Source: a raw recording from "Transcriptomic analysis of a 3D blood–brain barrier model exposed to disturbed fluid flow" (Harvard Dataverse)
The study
The authors build a bifurcating channel, nominal diameter 944 µm, lined with human brain endothelial cells (hCMEC/D3) and surrounded by smooth muscle cells and astrocytes in a collagen-based gel. They compare regions of disturbed and fully developed flow, and test the role of lumican, a small matrix proteoglycan, in barrier function.

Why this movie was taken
It is one of a set of permeability recordings, one per stage position (here 2 of 3). The file name suggests endothelial lumican siRNA knockdown with lumican added to the gel; the dose is not in the file. After 24 h of flow, the live vessel is perfused with 4 kDa FITC-dextran at 10 µL/min (assay inferred). Grey is widefield dextran fluorescence, without optical sectioning; cells are unlabelled. 21 frames, about 30 s apart, 0 to 600 s; 4.88 µm per pixel, field 3.3 mm wide. Contrast is fixed, gamma 0.8; brightness cannot be compared between movies. Frames are not registered, so whole-field shifts are likely stage or device movement. The delay from dye start, flow region and flow direction are unknown.

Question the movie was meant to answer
How does tracer fluorescence inside and outside the lumen behave over ten minutes in this condition?

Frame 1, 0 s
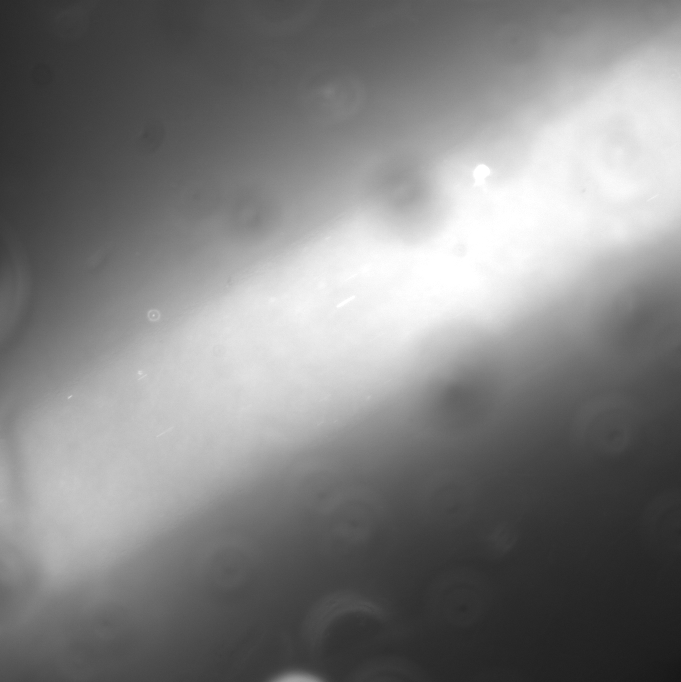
The vessel is an engineered brain microvessel in which hCMEC/D3 endothelial cells line a channel through a collagen gel holding smooth muscle cells and astrocytes. In a brain endothelium, tight junctions such as those built from claudin-5 seal the gaps between cells. A 4 kDa dextran has no dedicated carrier, so it should cross mainly between cells, or through defects in the lining, and then diffuse through the matrix. Lumican binds collagen fibrils and can signal to cells. Here the endothelium has probably had its own lumican silenced while the gel supplies it, so the recording probes how well this combination retains tracer.

The lumen is already loaded with FITC-dextran: it forms a continuous bright band roughly 0.85 mm across, close to the nominal channel diameter. Short streaks aligned with the vessel are probably particles or shed cells carried by the perfusate during the exposure, which suggests flow. The gel is not dark; signal fades gradually away from both walls and reaches farther on one side. That halo could be tracer that has already crossed, but widefield blur from a thick, bright lumen would look similar, so one frame cannot measure leak. The change over time will be more informative.

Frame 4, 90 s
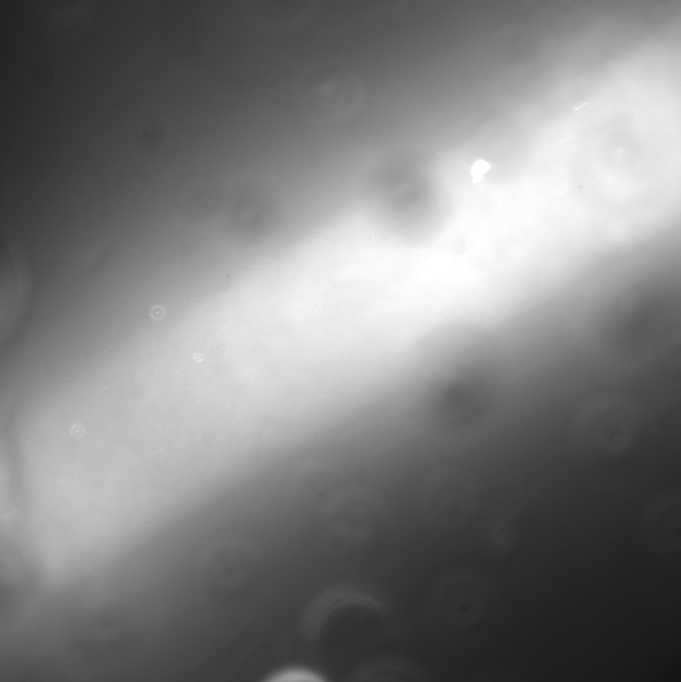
Tracer is not visibly building up in the gel. On the side with the longer halo the gel dims, least beside the wall (about 2%) and most far from it (roughly 15% about a millimetre away), and the far gel on the other side dims by several per cent too. The lumen stays loaded and about as wide, although the whole vessel slides roughly 20–25 µm toward the long-halo side, which by itself brightens one border and darkens the other. Fresh streaks appear at different places in the lumen in successive frames, so perfusion is probably still renewing the dextran. A ringed particle near that wall creeps about 25 µm along the vessel, while a bright clump only follows the drift, as if held.

The dimming is strongest far from the vessel. A 4 kDa dextran diffusing freely, at about 1.5 × 10⁻⁶ cm²/s in water (PMC3821608), would spread only about 150 µm in this time, so diffusion from the wall is unlikely to explain it. More likely, part of the halo came from dye above or below the focal plane that is washing out or shifting; bleaching of unrenewed tracer could add to it. Slow leak across the endothelium could still be hidden beneath this falling background.

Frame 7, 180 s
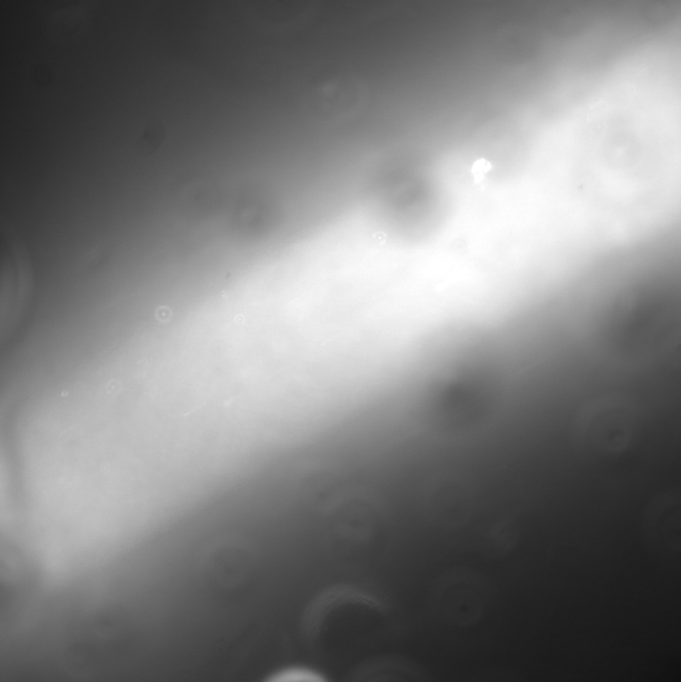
The vessel keeps a loaded lumen of about the same width, and no front of tracer advances into the gel on either side. Beside both walls the gel is nearly steady; the far gel on the long-halo side goes on dimming, a broad change with no focal plume at the wall. That fits a fading background more than transport across the endothelium, so the barrier shows no gross breach here, though slow leak remains possible.

The ringed particle keeps creeping, by roughly 30 µm over 90 s, while a nearby dark speck and the bright clump hardly move. Perfusion at 10 µL/min should average about 0.2 mm/s in this channel, so the particle is probably in nearly still fluid beside a surface. A second ring travels about 270 µm toward the brighter end and closes on the long-halo wall, slowing from about 4 to 2 µm/s as it does so, as expected for a body entering the slow layer by the lining. New streaks still appear, so flow probably continues, but these slow particles alone do not establish its direction.

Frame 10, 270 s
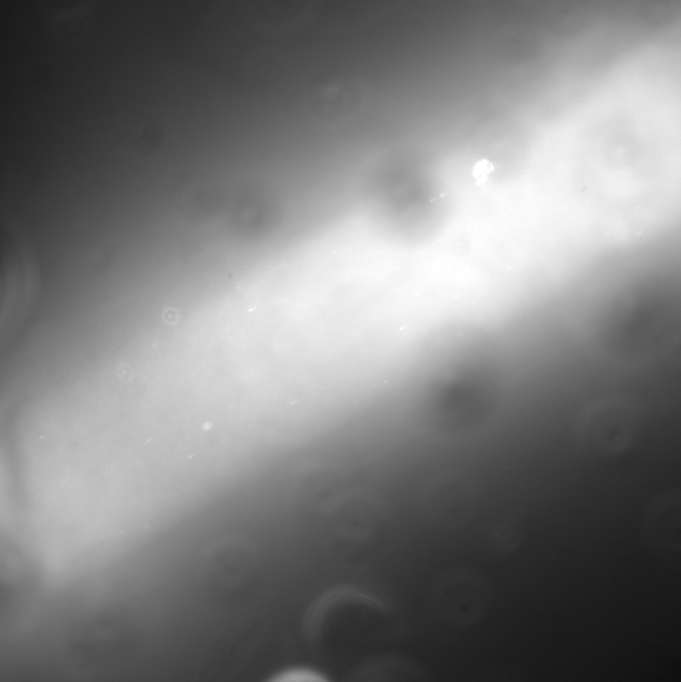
The endothelial lining still holds a strong tracer gradient. The lumen stays loaded and about as wide, and no plume forms at either wall. Beside the walls the early decline has stopped: the gel on the short-halo side edges up by 1–2%, too little to call leak by itself, and the near gel on the other side is level. Farther out the long-halo gel still dims slowly, so a fading background continues beneath. A plateau here does not show a tight barrier: slow paracellular entry could be balanced by that fading.

Fresh streaks keep appearing parallel to the vessel, including one near the wall beside the bright clump, which supports continuing perfusion. Their lengths vary, as expected if particles ride at different depths in a flow that slows toward the endothelium. The longest, near 150 µm, would mean more than 1 mm/s if drawn within the 80 ms exposure, several times the expected mean; pump pulses or a narrower flow path could explain that.

The ringed particle moves about 35 µm, but the clump and dark speck also shift by roughly 10–15 µm, probably device drift; its own creep is therefore nearer 20–25 µm.

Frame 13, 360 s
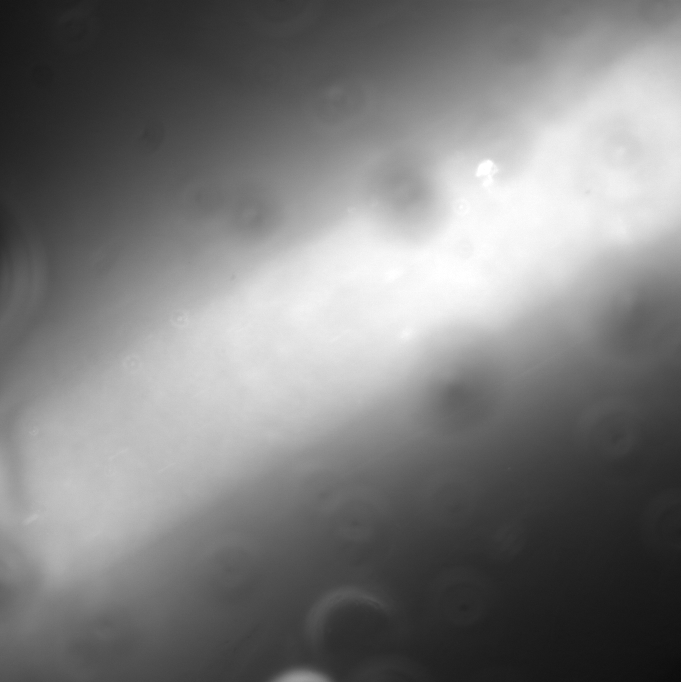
Tracer is probably beginning to accumulate outside the lumen on the short-halo side. Measured from the moving wall, the gel there has gained about 2% since 270 s and 3–4% since its low point at 120–150 s, while lumen fluorescence has not risen. The gain is a broad band along the whole vessel with no focal plume, as expected from diffuse crossing rather than one hole. The near gel on the other side is level or barely up, and its far part still fades. In other work hCMEC/D3 monolayers pass measurable 4 kDa dextran (PMC3623852) and form only moderately tight barriers, most likely because claudin-5 is low (PMC7449095), so slow paracellular leak is plausible. A change in out-of-focus dye could mimic so small a gain. If leak were large, six minutes of diffusion should carry dextran a few hundred micrometres, and a much broader shoulder would be expected.

Short streaks still change position within the lumen, so perfusion likely continues. The clump and speck shift another 15–20 µm, consistent with drift. Beyond that, the ringed particle creeps about 30 µm and the second ring about 50 µm toward the brighter end, both far slower than the expected mean flow, as in near-stagnant fluid beside a surface.

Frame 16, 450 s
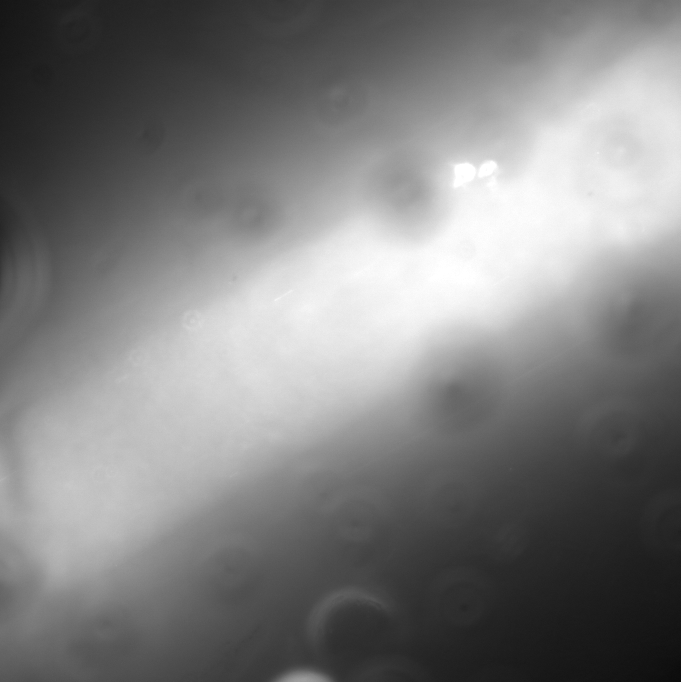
The gel now gains tracer signal beside both walls. Since 360 s it brightens by about 4–5% on the short-halo side and 3% on the other, within roughly half a millimetre of the lining, while the lumen rises by less than 1%. Blurred lumen light should grow only in proportion to the lumen, so dextran crossing the endothelium along its length and spreading in the matrix is the likelier source, though a slow change in focus or out-of-plane dye is not excluded.

Between 420 and 450 s the perfusate probably delivers an aggregate to the vessel margin: a second intensely fluorescent clump, roughly 100 µm across, appears beside the one already held there. Its outline is compact rather than streaked, so it is slow at that moment, probably in slower fluid near the lining; one frame cannot show whether it stays. It could be shed endothelial cells that took up or bound dextran, or clumped tracer; the unlabelled image cannot tell. No plume spreads into the gel from this site, so the arrival is not evidence of a local breach.

New streaks support continuing flow, while the ringed particle creeps roughly 55 µm beyond device drift, somewhat faster than before.

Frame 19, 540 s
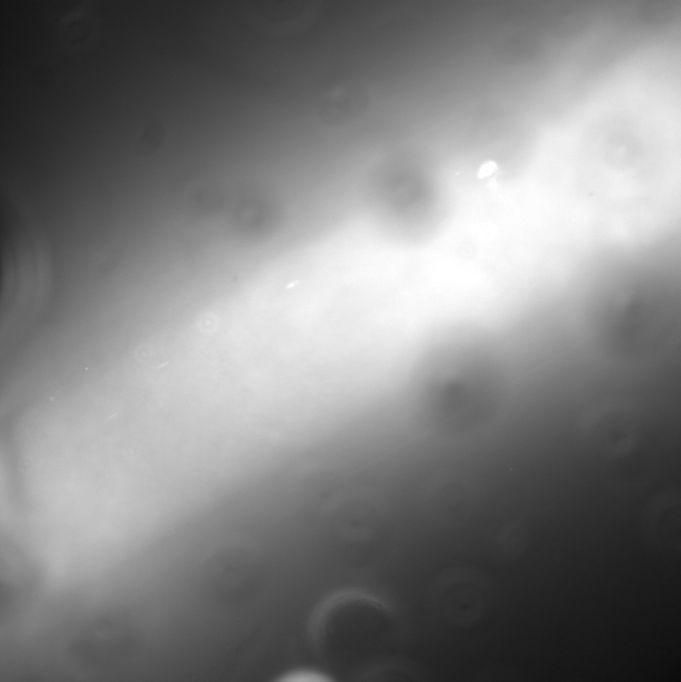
Dextran goes on gathering outside the endothelium. In 90 s the gel within about half a millimetre of either wall brightens another 5–7%, while lumen fluorescence rises by under 1%. The gain forms broad bands along both walls, with no plume at the bright clump, so crossing is probably diffuse and paracellular rather than through one breach. The steep lumen gradient remains, so the lining still retains most tracer. Widefield light mixes depths, so the leak rate cannot be read directly.

The perfusate carries the second aggregate away within 30 s of its appearance, so it had only paused or was passing slowly. The original clump stays put, so it is held, but whether by the lining or the gel is unclear. Smaller bright bodies appear elsewhere in the lumen at 510 and 540 s; I cannot tell whether they are fragments of the aggregate.

The ringed particle creeps about 75 µm toward the brighter end, just under 1 µm/s and only slightly faster than before, while the clump shows almost no drift. It has come inward across the lumen border seen in focus, from about 85 µm outside it at 0 s to about 60 µm inside, while its ring widened. It is therefore at another depth, perhaps following the curved lining.

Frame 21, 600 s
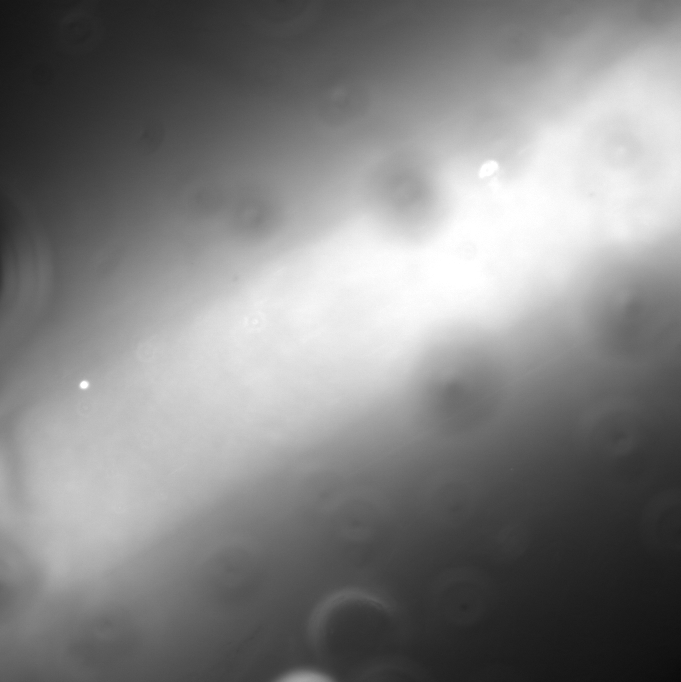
The endothelium ends the ten minutes holding a steep tracer gradient but not a sealed one. Between 150 and 500 µm from the wall the gel is now about 14–17% brighter than at its low point on the short-halo side and 11–12% brighter on the other, while the lumen has gained only about 2%. Relative to 0 s these near-wall zones are up by 13–15% and 6–8%, although far long-halo gel remains about a quarter dimmer. Net tracer entry along both walls, probably between endothelial cells, is the likeliest reading; the fading background would make it look smaller than it is. No focal breach appears, a focus effect cannot be excluded, and one position cannot isolate lumican's effect.

The ringed particle accelerates, moving about 80 µm and then 145 µm in successive 30 s steps while cutting inward from the wall, which supports its entry into faster fluid. A newly arrived ring, if it is one object, moves a few hundred micrometres toward the same brighter end from 540 s, so near-wall flow probably runs that way. The second ring, which slowed as it neared the wall, now barely moves.

A compact bright body, roughly 40 µm across, appears by the long-halo wall only at 600 s. It is probably a small aggregate in slow fluid; whether it lodges is unknown.

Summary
HCMEC/D3 endothelial cells line the channel and separate perfused 4 kDa FITC-dextran from a collagen gel holding smooth muscle cells and astrocytes. In brain endothelium, tight junctions restrict passage between cells; tracer that crosses should spread through the matrix by diffusion. The lumen is loaded at 0 s and stays so, at about the same width (roughly 0.85 mm) and within about 2% of its starting brightness, to 600 s. Gel fluorescence has two phases. First it falls, most strongly far from the vessel on the long-halo side and until about 390 s there, probably because out-of-focus dye or background fades. Then the gel beside the walls brightens, detectably by 360 s on the short-halo side and on both sides by 450 s, through to 600 s. The gain forms broad bands along the vessel with no focal plume.

Perfusion probably continues, because new streaks appear in the lumen in successive frames. A ringed particle creeps near one wall, then accelerates after about 540 s while moving inward. A second bright aggregate appears beside a retained clump at 450 s and is gone by 480 s. A smaller bright body appears near the long-halo wall at 600 s.

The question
Inside the lumen, tracer fluorescence stays high and almost constant. Outside, it dips and then rises. Measured 150–500 µm from the moving wall, the gel gains about 14–17% on the short-halo side and 11–12% on the other between its low point (120–210 s) and 600 s, against about 2% in the lumen. Blur from the lumen should scale with the lumen, so slow diffuse leak across the endothelium is the likeliest cause; a change of focus or out-of-plane dye is not excluded. At position 1 of the same series, a steadier recording, the gel beside both walls rises throughout, by 30–39% against 7% in the lumen, which supports leak. hCMEC/D3 monolayers are known to pass 4 kDa dextran (PMC3623852). A large local breach is unlikely. The frames give no permeability coefficient, since blur, background fading and an unknown dye start distort the gradient. They also cannot show what lumican does, which needs matched knockdown and control vessels, with and without lumican in the gel, measured the same way.

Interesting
First, the retained clump changes from rounded with a tail at 0 s to lobed at 360 s and oval at 600 s. It could be shed or dying cells that took up dextran, or clumped tracer, being reshaped or turned by flow; a focus change could contribute. Confidence is low. Nuclear, viability and CD31 stains with confocal sections would identify and place it.

Second, two ringed particles behave oppositely near the same wall. One creeps at about 1 µm/s or less for minutes, then reaches about 5 µm/s while moving inward; the other slows from about 4 µm/s to well under 1 µm/s as it nears the wall. Both fit a steep drop in flow speed beside the lining, though release of a weak attachment could start the first. Confidence is moderate for the speeds, low for adhesion. Fast tracking of beads with and without adhesive coats would separate the two.

Third, the halo is unequal on the two sides, and its longer side fades most while the other gains most. This could reflect channel geometry, earlier one-sided leak or settling background. Confidence is moderate for the changes, low for their cause. Pre-dye frames, confocal imaging and an impermeant large dextran would help.

